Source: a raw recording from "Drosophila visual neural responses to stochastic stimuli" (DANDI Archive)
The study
The authors image neurons of the motion-detection circuit in the optic lobe of living fruit flies viewing visual stimuli, and alter single cell types to ask how the timing of excitatory and inhibitory inputs sets the speed tuning of motion detection. T4 (light edges) and T5 (dark edges) are direction-selective; Mi4 is one of the inhibitory inputs to T4.

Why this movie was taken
It is one of many recordings across genotypes and controls, collected to compare T4/T5 responses; it was not chosen for what it shows. This female fly has Mi4 synapses blocked by tetanus toxin. T4 and T5 carry GCaMP6f (brighter when calcium rises), imaged by two-photon at 930 nm. Left: fluorescence, fixed contrast. Right: dF/F against each pixel's 25th percentile in this clip, black -40.2%, white +215.2%, dim pixels damped. 195 frames, 0 to 59.69 s, each averaging 4 raw frames (about 0.31 s, taking the stated 13 Hz; a series header says 3 Hz). Only raw frames 1-780 of 12762 are included. Stimulus content and times, and scale, are not recorded. The data appear already motion-corrected, so black margins and jumps can occur; horizontal stripes or uniform flicker are probably stray stimulus light. Orientation may be rotated or mirrored.

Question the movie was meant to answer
With Mi4 output blocked, does calcium in T4 and T5 neurons change during the session, and if so where and when?

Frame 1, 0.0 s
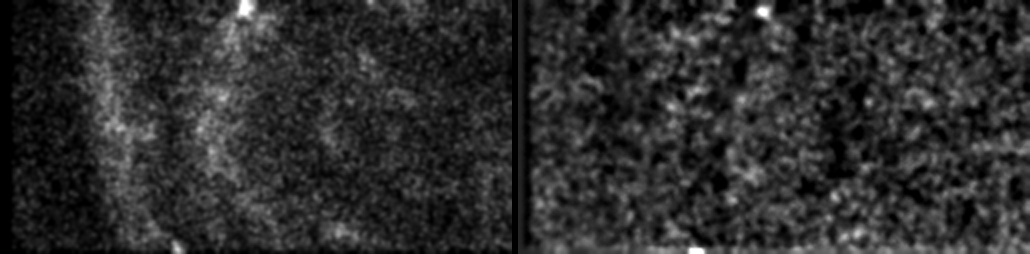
T4 and T5 are the fly's first direction-selective motion neurons. T4 dendrites lie in the innermost medulla layer and T5 dendrites in the first lobula layer; both send axons to the lobula plate, where four layers each collect one preferred direction. From other work, T4 compares excitation from Mi1 and Tm3 with delayed or offset inputs, including inhibition from Mi4, so the timing of inhibition helps set which speeds drive it. Here tetanus toxin cleaves synaptobrevin in Mi4 and stops its vesicle release. T4 loses that direct inhibition, while T5, which takes its input from OFF-pathway Tm cells, should be affected less directly.

GCaMP6f shows the labelled neurites as two curved bands with fainter patches beyond the second. They are probably layers of T4/T5 arbors, but without a scale or known orientation I cannot assign them to medulla, lobula or lobula plate. Most of the neuropil is near its low baseline at this moment: dF/F is fine-grained speckle, including in the close-up, with no layer or column raised as a unit. One compact spot at the top end of the second band is bright and above its own baseline, possibly an active terminal. Another lies at the lower border, where motion correction could mimic a response. One frame cannot show whether either is a calcium transient.

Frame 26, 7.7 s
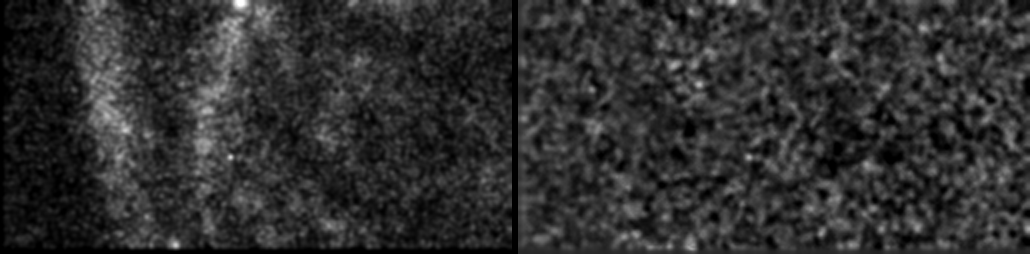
T4 and T5 spend most of these 7.7 s near their low calcium baseline, but not all of it. At 0.6 s GCaMP6f in the upper and middle second band, and in a fine branch near its top end, rises by about a third and is largely back by 0.9 s, while the first band and the patches beyond the second do not rise. The tissue jumps slightly in the same frame, so part of this could be motion, but the brightening of one set of arbors is probably a brief calcium response. For the rest of the interval no layer or column rises, although weak or single-cell responses could be lost in the noise.

So blocking Mi4 output does not produce visible runaway activity here. T4 would still need excitation from Mi1 and Tm3, and it keeps other inhibitory inputs on the same part of its dendrite, C3 and CT1 (PMC6338461). A steadily raised calcium level would be hidden because each pixel is compared with itself.

The compact spot I called a possible active terminal now looks more like a constantly bright structure: it stays bright while shifting slightly toward the border, and its dF/F fades. The lower-border signal rises and fades as a strip, also consistent with motion.

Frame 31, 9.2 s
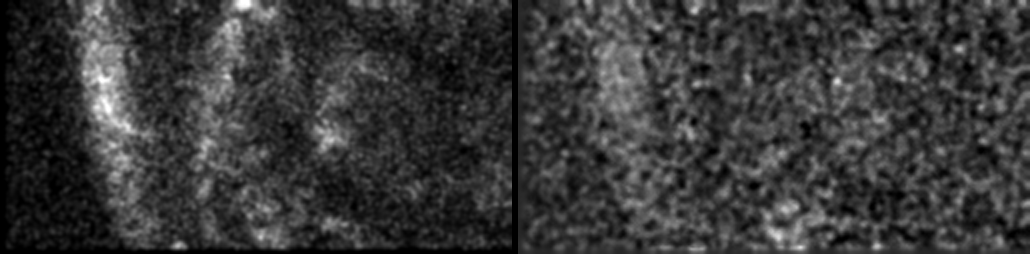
T4/T5 neurites begin the first broad calcium rise of the clip. They stay near baseline until about 8.6 s. At 8.9 s GCaMP6f rises in the upper first band and in a patch near the lower border, and by 9.2 s the first band's upper half is 55-70% above baseline across its width, with a weaker rise further along, so many neighbouring arbors are probably active together. A fainter patch and the cluster beyond the second band also brighten, while the second band changes much less.

The whole field, including the background outside the tissue, also begins to brighten slowly from about 8 s. That even rise is probably stray light from the stimulus screen, and it is far too small to explain the band. Instead it suggests a cause: the screen is growing lighter, and T4/T5 respond as it does. In other work T4 answers moving light edges and T5 moving dark edges (PMC7069908), so T4 is the likelier source here. If so, its excitatory drive still works without Mi4 output. The first band's identity remains unproven, and there is no control here to show altered tuning.

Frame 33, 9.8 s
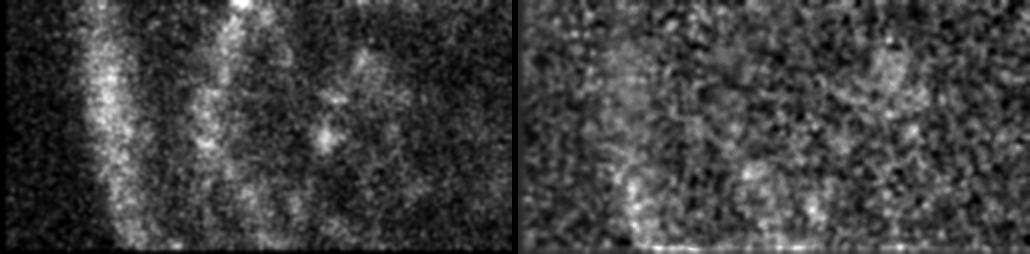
The calcium rise in T4/T5 neurites spreads along the first band. By 9.5 s the GCaMP6f increase reaches from the upper half to the lower end, and by 9.8 s the lower end is strongest, nearly double its baseline, while most of the upper half is still 50-70% up. Beyond the second band, the fainter arc and its cluster brighten at 9.5 s and remain raised. The second band joins at 9.8 s with a rise of roughly 20-45% along its upper and middle length.

Because columns map visual space, a light feature crossing the fly's view would excite neighbouring cells in turn, which could explain peaks moving from the upper to the lower first band while the screen brightens. The upper arbors have not switched off, so either excitation continues there or their calcium clears slowly. A small sideways image shift may sharpen the band's outer edge at 9.8 s and the lower-border strip is probably motion, but the rise extends across the band's width.

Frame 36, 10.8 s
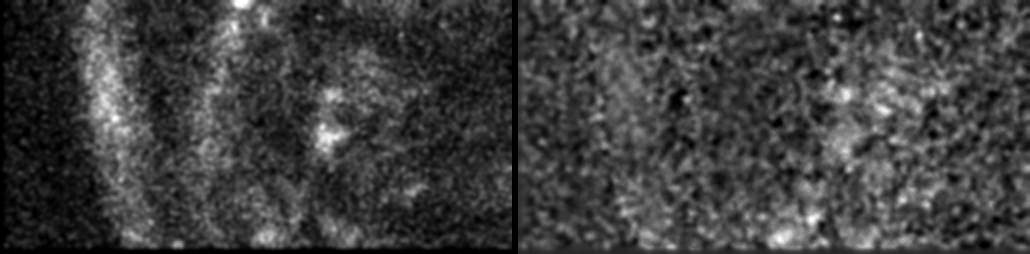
T4/T5 activity continues to pass between arbors, but each region stays active for one to several seconds, so the responses overlap. At 10.2 s GCaMP6f peaks at about twice baseline across the first band's lower end and in a rounded patch beyond the second band's lower end. By 10.8 s the lower first band is still about 50-70% up, while the patch contracts toward the lower border. The second band's brief rise is nearly over. The inner far arc is still climbing at 10.8 s, as is its brightest cluster, which began to rise at about 9 s.

Different arbors peaking in turn fits a light feature crossing the column map while the stray screen light keeps increasing, or successive motion directions recruiting different subtypes; without the stimulus itself I cannot choose. The responses already begin to fall in the first band while the screen is still brightening, so T4/T5 signals are not simply following light level. That early fall does not appear to need Mi4 release, if T4 contributes to it, but C3 and CT1 inhibition remains.

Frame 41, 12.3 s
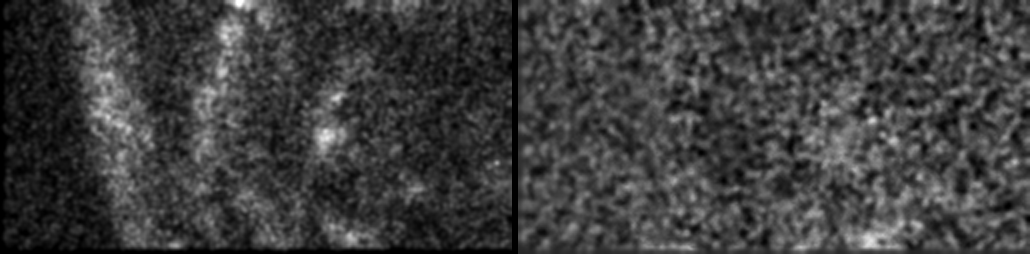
The T4/T5 response narrows to a few arbors while the rest wanes gradually. GCaMP6f in the first band is still about 15-60% above baseline at 11.4 s, strongest toward the lower end, and about 5-35% above it at 12.3 s, so it fades over several seconds from its peak. The broad rise in the far arc shrinks to a compact patch beside its brightest cluster. That patch is strong at 11.4-11.7 s and close to baseline by 12.3 s; the cluster peaks at 11.7 s and then falls more slowly. Near the lower border, the patch active at 10.8 s fades as its neighbour, farther from the second band, peaks at 11.7 s and is still clearly raised at 12.3 s.

The handover again suggests successive recruitment of different arbors, probably by a moving or changing stimulus. The compact patch's fall within about half a second implies that its calcium entry stopped abruptly, whereas the first band, cluster and border site decline slowly enough to suggest some continued drive. Activity is ending as the stray screen light nears its brightest level. No wider spread appears, even with Mi4 blocked.

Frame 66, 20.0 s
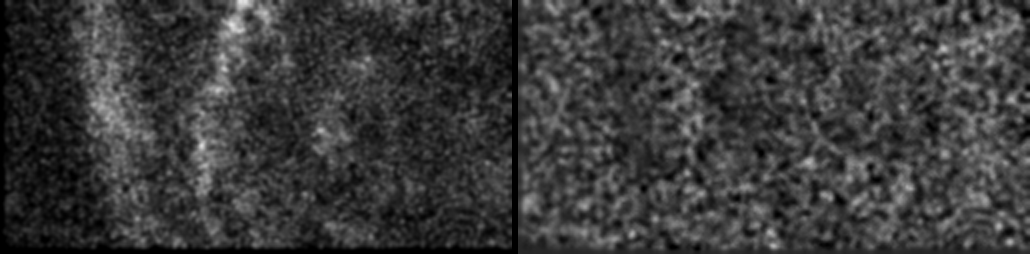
T4/T5 neurites return to their quiet state. The lower-border site is close to baseline by about 13.5 s, while the far arc's brightest cluster and a patch outside it keep declining until about 15 s. After that no layer or column shows a clear coordinated GCaMP6f rise, although brief or weak responses could be missed. The image jumps at 15.4-15.7 s without brightening any arbor, and the strip along the lower border at 16.0 s is probably the same motion.

The background outside the tissue stays brighter than before the episode until about 20 s, so the screen was probably still light while these neurons were silent. That suggests T4/T5 respond to the change, perhaps a moving light border, and not to steady light, as expected of motion detectors. Losing Mi4 output does not leave the array visibly firing under that steady light, nor rebounding afterward.

The cluster's dimming is therefore probably the tail of its calcium response at first, and only later a matter of focus; it settles brighter than it was before 8 s. The second band's apparent gain by 20.0 s is small and fits the added background light or focus.

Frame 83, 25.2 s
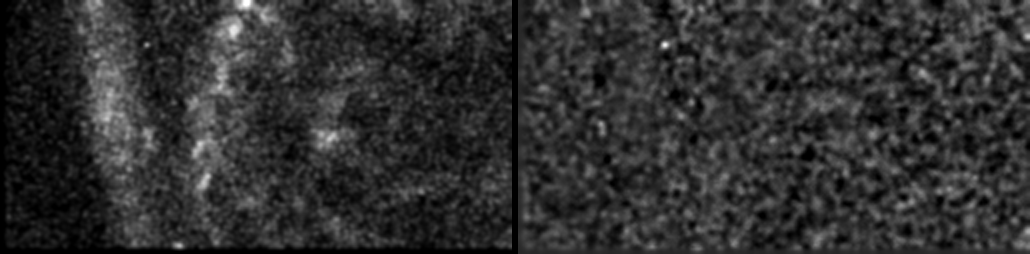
The second band's T4/T5 arbors respond on their own as the rest of the array stays quiet. From 22.2 to 23.1 s GCaMP6f rises by about 20-35% in its upper and middle parts: first near the upper end at 22.5 s, then strongest in a compact stretch of the middle at 22.8-23.1 s, and it is nearly gone by 23.4 s. A weak rise appears beyond the band's lower end at 23.1 s. The first band and far arc show no matching response.

The background outside the tissue is falling at this time, so the screen was probably darkening. A response to darkening in the second band, but not in the first, hints that OFF-driven T5 arbors lie there and that the first band is dominated by T4, since T5 prefers moving dark edges (PMC7069908). This is a guess: the event is small and seen once, and the second band also brightened briefly during the rising light at 9.8-10.2 s. The downward shift of its peak would fit a feature crossing the column map.

The far arc's cluster stays distinct without a clear dF/F rise. Pinpoint flashes between the bands at 24.3 and 25.2 s are too small and isolated to count as arbor responses.

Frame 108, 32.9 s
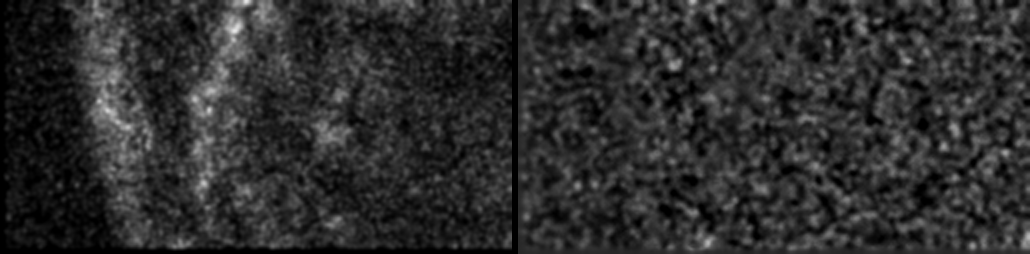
T4/T5 neurites are quiet from 25.5 to 32.9 s: neither band nor the far arc shows a sustained, coordinated GCaMP6f rise, and neither the broad episode at 9-12 s nor the second-band response at 22-23 s recurs. The background outside the tissue has fallen to its lowest level by about 26 s and stays there, so the screen was probably dark and unchanging or nearly so. Having been silent in steady light, the array is also silent in steady dimness, even without Mi4 output, as expected if these cells need visual change.

The best candidate for activity is a faint dF/F rise beside the far arc's brightest cluster at 27.7 s. It is gone by 28.9 s and barely exceeds the surrounding speckle, so I would not call it a response. The cluster is dimmer at 28.9 s and distinct again at 31.7 s without a matching dF/F rise, which still fits bright resting fluorescence moving slightly through focus. The lower-border strip at 28.9 s is again probably tissue motion.

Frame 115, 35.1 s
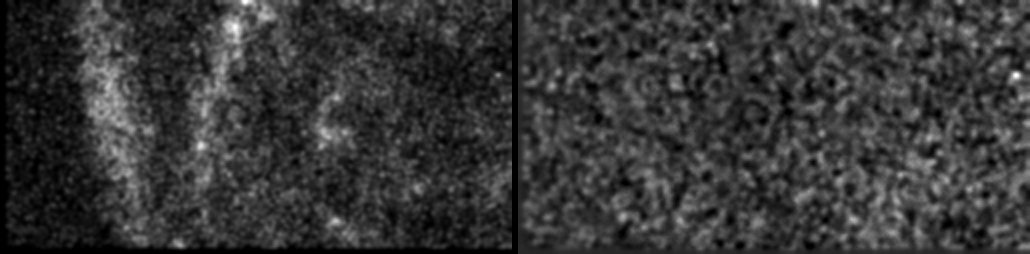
T4/T5 neurites leave their quiet state at the very end of this interval. Through about 34.8 s the two bands and the far arc stay near baseline. At 35.1 s GCaMP6f is modestly higher in the lower first band, by about 15-30%, and by about 45-55% in the patch near the lower border and in a small patch outside the far arc. The rise is only just above noise in each place, but three separate arbor groups changing in one 0.31 s average suggests the start of shared excitation.

The more diffuse dF/F increase from about 33.8 s is something else. The tissue-free background brightens with it, so it is probably stray light from a screen growing lighter again, exaggerated in dim pixels, and not weak calcium entry in fine processes. Its timing matters: the first episode also began as the background light was climbing, which points to a visual cause.

The far arc's cluster looks more sharply hooked at 35.1 s without a matching dF/F rise, again suggesting high resting fluorescence rather than activity.

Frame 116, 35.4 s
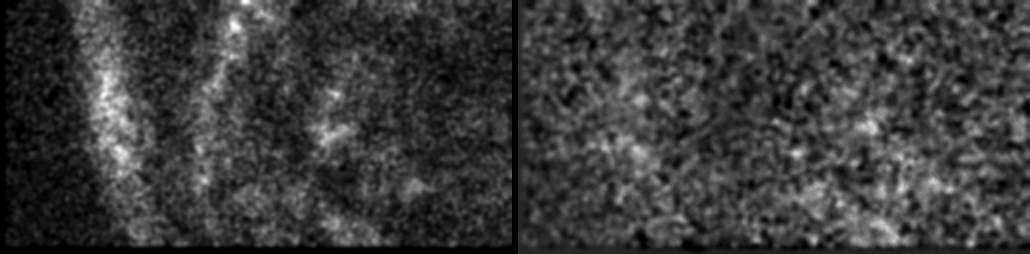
T4/T5 neurites launch a second coordinated calcium episode. The modest rises of 35.1 s jump by 35.4 s: GCaMP6f is about 50-65% above baseline along the middle and lower-middle first band, about 40% up in the haze beyond the second band's lower end, and nearly doubled in the patch near the lower border and in the small patch outside the far arc. The far arc's cluster also brightens, with a small dF/F rise on its outer side. The second band again changes little at this moment.

Several separate arbor groups rising together suggests shared excitatory drive, probably visual, rather than one cell firing alone. The stray background light has been climbing since about 33.5 s, and its even, gradual increase cannot produce these patterned, abrupt rises. So as in the first episode, these arbors become active while the screen is probably lightening. The first band and far arc therefore still respond after more than 20 s of quiet with Mi4 output blocked, with a first-band onset nearly as strong as the first time.

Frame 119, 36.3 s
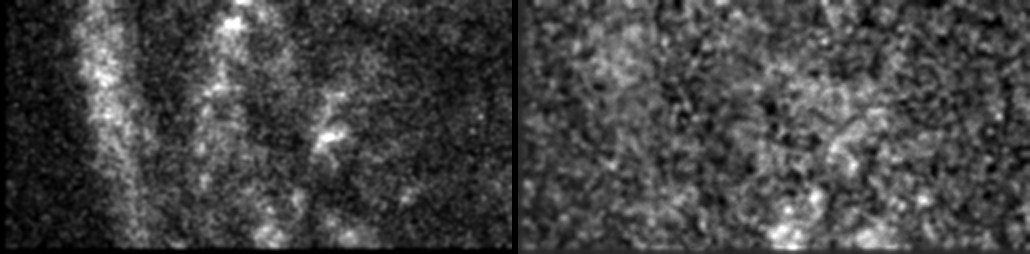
The second episode is real: T4/T5 calcium builds over about a second and moves between arbors. In the first band, the strongest GCaMP6f rise shifts from the middle-lower stretch at 35.4 s to the lower end at about 36.0 s and to the upper part by 36.3 s, where it reaches about 75-80%, as strong there as in the first episode; the middle stays about 45% up. Beyond the second band's lower end, the haze strengthens toward the lower border and has doubled, with bright clumps, by 36.3 s. The neighbouring border patch is strongest around 36.0 s, and a diffuse rise around the far arc resolves into curved, neurite-like lines.

The second band now joins in: at 36.3 s its upper half and the fine branch near its top rise by about 40%, its largest response so far, after doing almost nothing at 36.0 s.

Because regions change in opposite directions, rigid tissue movement is an unlikely sole cause. Neighbouring columns recruited in turn by a moving feature would fit. The first band's upper part responds late here, whereas it led at 9-10 s, so motion may have reversed, but a changed pattern could also do this.

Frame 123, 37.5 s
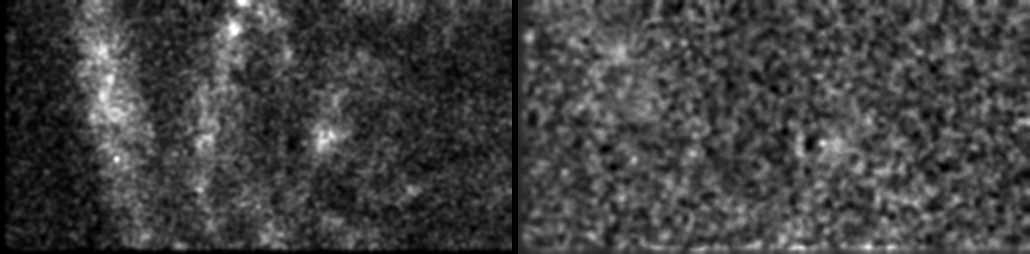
The second T4/T5 episode passes its peak, and its regions decline at different rates. The first band is still building at first: GCaMP6f in its upper and middle stretches reaches about 70-90% at 36.9 s, then falls to about 50-70% by 37.5 s. The second band stays about 25-45% up at 36.6-36.9 s and is close to baseline by 37.5 s, so its response lasts about a second. Beyond the second band's lower end, the clumps halve between 36.9 and 37.2 s and are still about a third above baseline at 37.5 s. The border patch falls from 36.6 s, and the far arc's curved lines contract to a patch at the cluster, which fades steadily.

The middle first band thus peaks late, after an earlier smaller rise, while the lower end peaked first. That supports recruitment in a different order from the first episode, probably because the stimulus moved or varied differently. Staggered declines suggest excitation stopped at different times across the arbors. Individual signals last about one to two seconds at half height, so their decline again does not appear to require Mi4 release. The adjacent light and dark spots at the cluster at 37.5 s probably reflect a small tissue shift.

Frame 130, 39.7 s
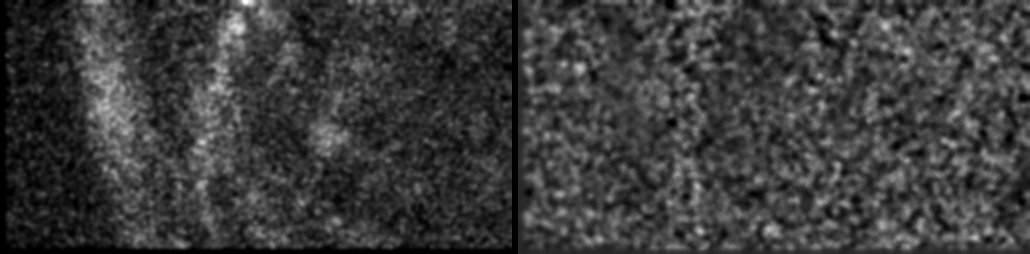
T4/T5 neurites finish the second episode and return to their quiet state. The first band declines from about 50-70% above baseline in its upper half at 37.5 s to about 40% at 37.8 s and 15-40% at 38.2 s, and reaches the noise at about 39 s. The far arc's cluster fades in parallel, from about 45% at 37.5 s to near baseline by 39.4 s, so its softening is mainly the tail of its calcium response. The first band is therefore active for nearly four seconds after the episode began. By 39.7 s no layer or column is raised as a unit.

The background outside the tissue levels off at about 38 s and stays high, so the cells settle once the screen stops brightening although it probably remains light. As after the first episode, no rebound or spread follows. With Mi4 output blocked, the array still settles, although a subtle effect on response timing could not be seen here.

A faint clump on the first band's inner edge at 39.4 s is largely gone by 39.7 s and is no stronger than earlier flicker.

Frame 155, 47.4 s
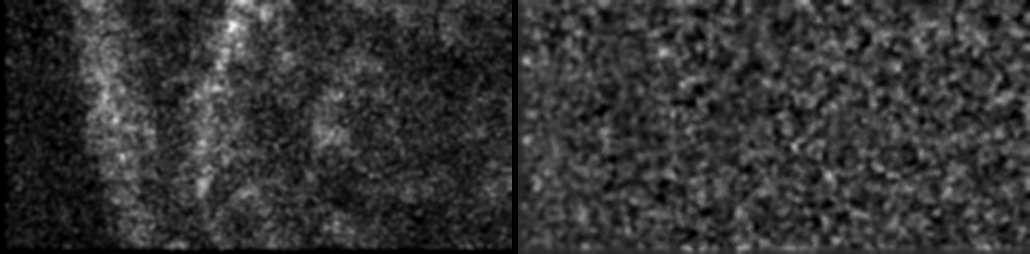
T4/T5 neurites stay quiet from 39.7 to 47.4 s. Neither band nor the far arc shows a coordinated GCaMP6f rise, although a weak local response could be missed. The background outside the tissue stays high until about 45 s and then starts to fall, so the screen was probably steadily light for most of this time. The cells' silence under it again suggests that they wait for visual change, even with Mi4 output blocked. No second-band response like that at 22-23 s appears as the light begins to fall this time, so darkening alone does not reliably drive these arbors; where or in which direction the change moves may matter.

The broad episodes began about 26 s apart, each as the light was rising, which fits a repeating stimulus, although two onsets cannot establish a rhythm.

The sharp pinpoints at 40.9 s are isolated and too small to be arbor responses, so they are probably detector noise. The lower-border strip turns dark at 42.2 s and bright at 43.7-44.9 s, as small tissue movements would produce. The far arc's cluster changes shape and sharpness without a matching dF/F rise, again fitting resting fluorescence moving slightly through focus.

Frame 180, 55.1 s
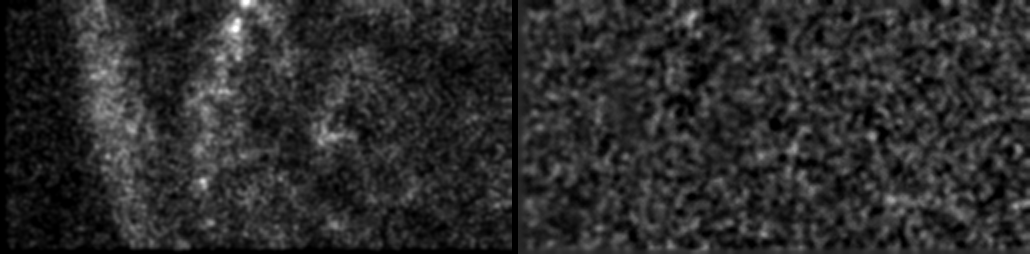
A small T4/T5 arbor, probably one cell's terminal or a few neighbouring ones, shows a strong local calcium rise while the rest of the array stays quiet. GCaMP6f lights up a compact clump near the lower border, below the far arc's cluster, where faint resting fluorescence was already visible. The clump goes from baseline at 50.5 s to more than double at 50.8 s, peaks at nearly three times baseline at 51.1 s, and is mostly gone by 51.4 s, so calcium entry lasted well under a second. A thin, slanting line beyond the far arc is clear at 51.1 s but not at 50.8 s, and was visible in the same place at 23.4 and 25.2 s, so it is probably a neurite moving through focus and need not belong to this arbor.

Neither band rises as a unit, unlike the broad episodes. The event comes just after the background light has reached its low level, so a local visual feature at the end of darkening could explain it, as could spontaneous firing; a brief focus shift is less likely, because the bands barely change. The array is therefore not wholly silent between episodes, but even with Mi4 output blocked, this activity neither spreads nor persists through 55.1 s.

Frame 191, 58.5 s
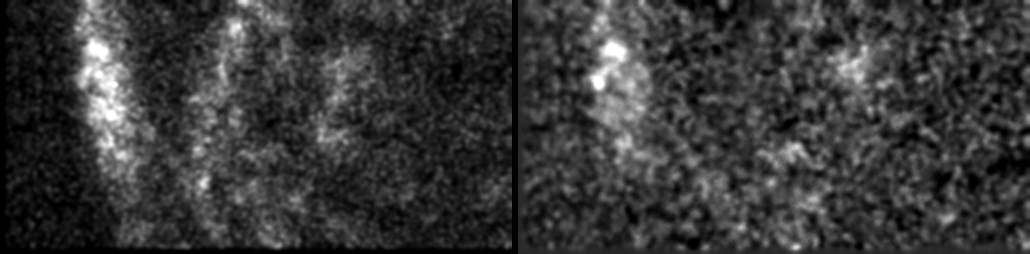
T4/T5 neurites begin a third coordinated calcium rise, this time strongest in the first band. They are still at baseline at 58.2 s, but by 58.5 s GCaMP6f has more than doubled across the width of that band's upper stretch, with two very bright knots on its outer edge. The rise weakens toward the lower end, which has not yet responded. The far arc's upper end and patches beyond the second band's lower end also brighten by about half, while most of the second band barely changes. The whole-field background has begun to climb from about 57.5 s, but so small and even a rise cannot explain this pattern, and nor would a focus shift.

Such a rapid rise in separate arbors suggests shared excitation, very probably visual, since for the third time a broad response starts as the screen light is rising. The knots may be a few strongly driven cells within a broader active group. The same regions are recruited as before, but in different proportions, as a varying stimulus would produce. If the first band is T4, strong drive still reaches it without Mi4 output; whether this response is abnormally large cannot be judged without a control.

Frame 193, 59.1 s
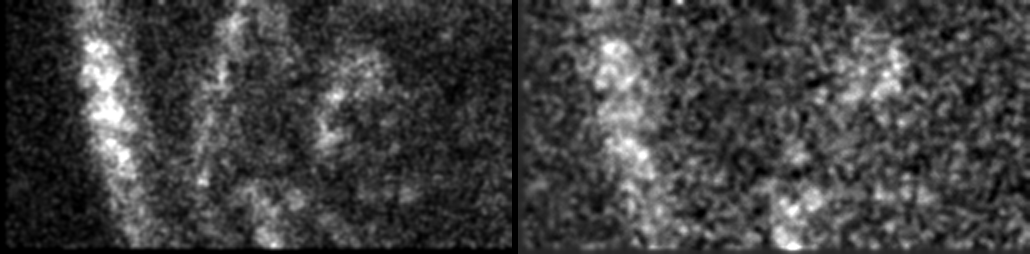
The third T4/T5 response widens from the upper first band into arbors that were quiet or weakly active at its start. At 58.8 s the GCaMP6f rise reaches the first band's lower-middle stretch, where a new bright knot appears, and by 59.1 s it extends to the lower end at about 90-100% above baseline. The two upper knots meanwhile fade. In the far arc, the rise spreads from a compact patch toward the outer side, and beyond the second band's lower end a haze condenses into bright clumps at the border. The second band rises only briefly, by about 15-25% at 58.8 s, and is mostly back near baseline by 59.1 s.

Recruitment down the first band, followed by the patch near the border, resembles the order at 9-10 s, so a similar stimulus may have returned; the second episode ran differently. The upper stretch stays raised while the lower joins, as it did at 9-10 s. Whether loss of Mi4 inhibition contributes to the size or duration of these signals cannot be told without a control.

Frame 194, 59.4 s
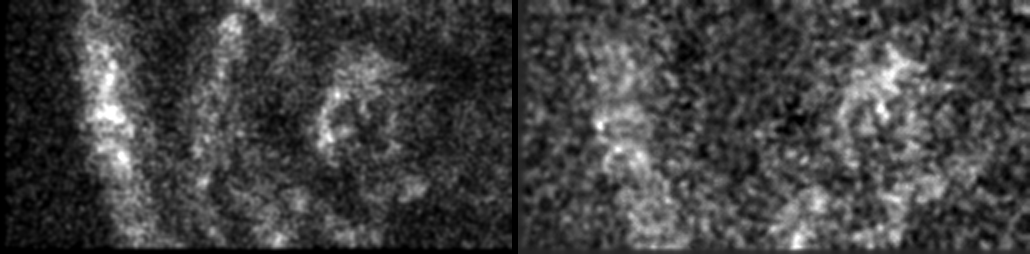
The third T4/T5 response moves on from the upper first band into the far arc and the neuropil between that arc and the lower border. GCaMP6f in the first band's upper stretch falls sharply within one 0.31 s average, by more than half at the very top, while its middle and lower end stay raised by about 80-100%. Beyond the second band's lower end, the clumps weaken and shrink. The far arc's rise instead extends inward as bright, strand-like patches, and a more diffuse increase appears below and outside it, near where the isolated arbor was active at 50.8-51.1 s. The second band is close to baseline.

Excitation of the uppermost arbors probably weakened or ended while other arbors were still being recruited. A slight tissue shift may explain the fine edges along the first band, but not opposite changes in separate regions. Staggered activity thus recurs with Mi4 output blocked; how the episode ends remains unknown.

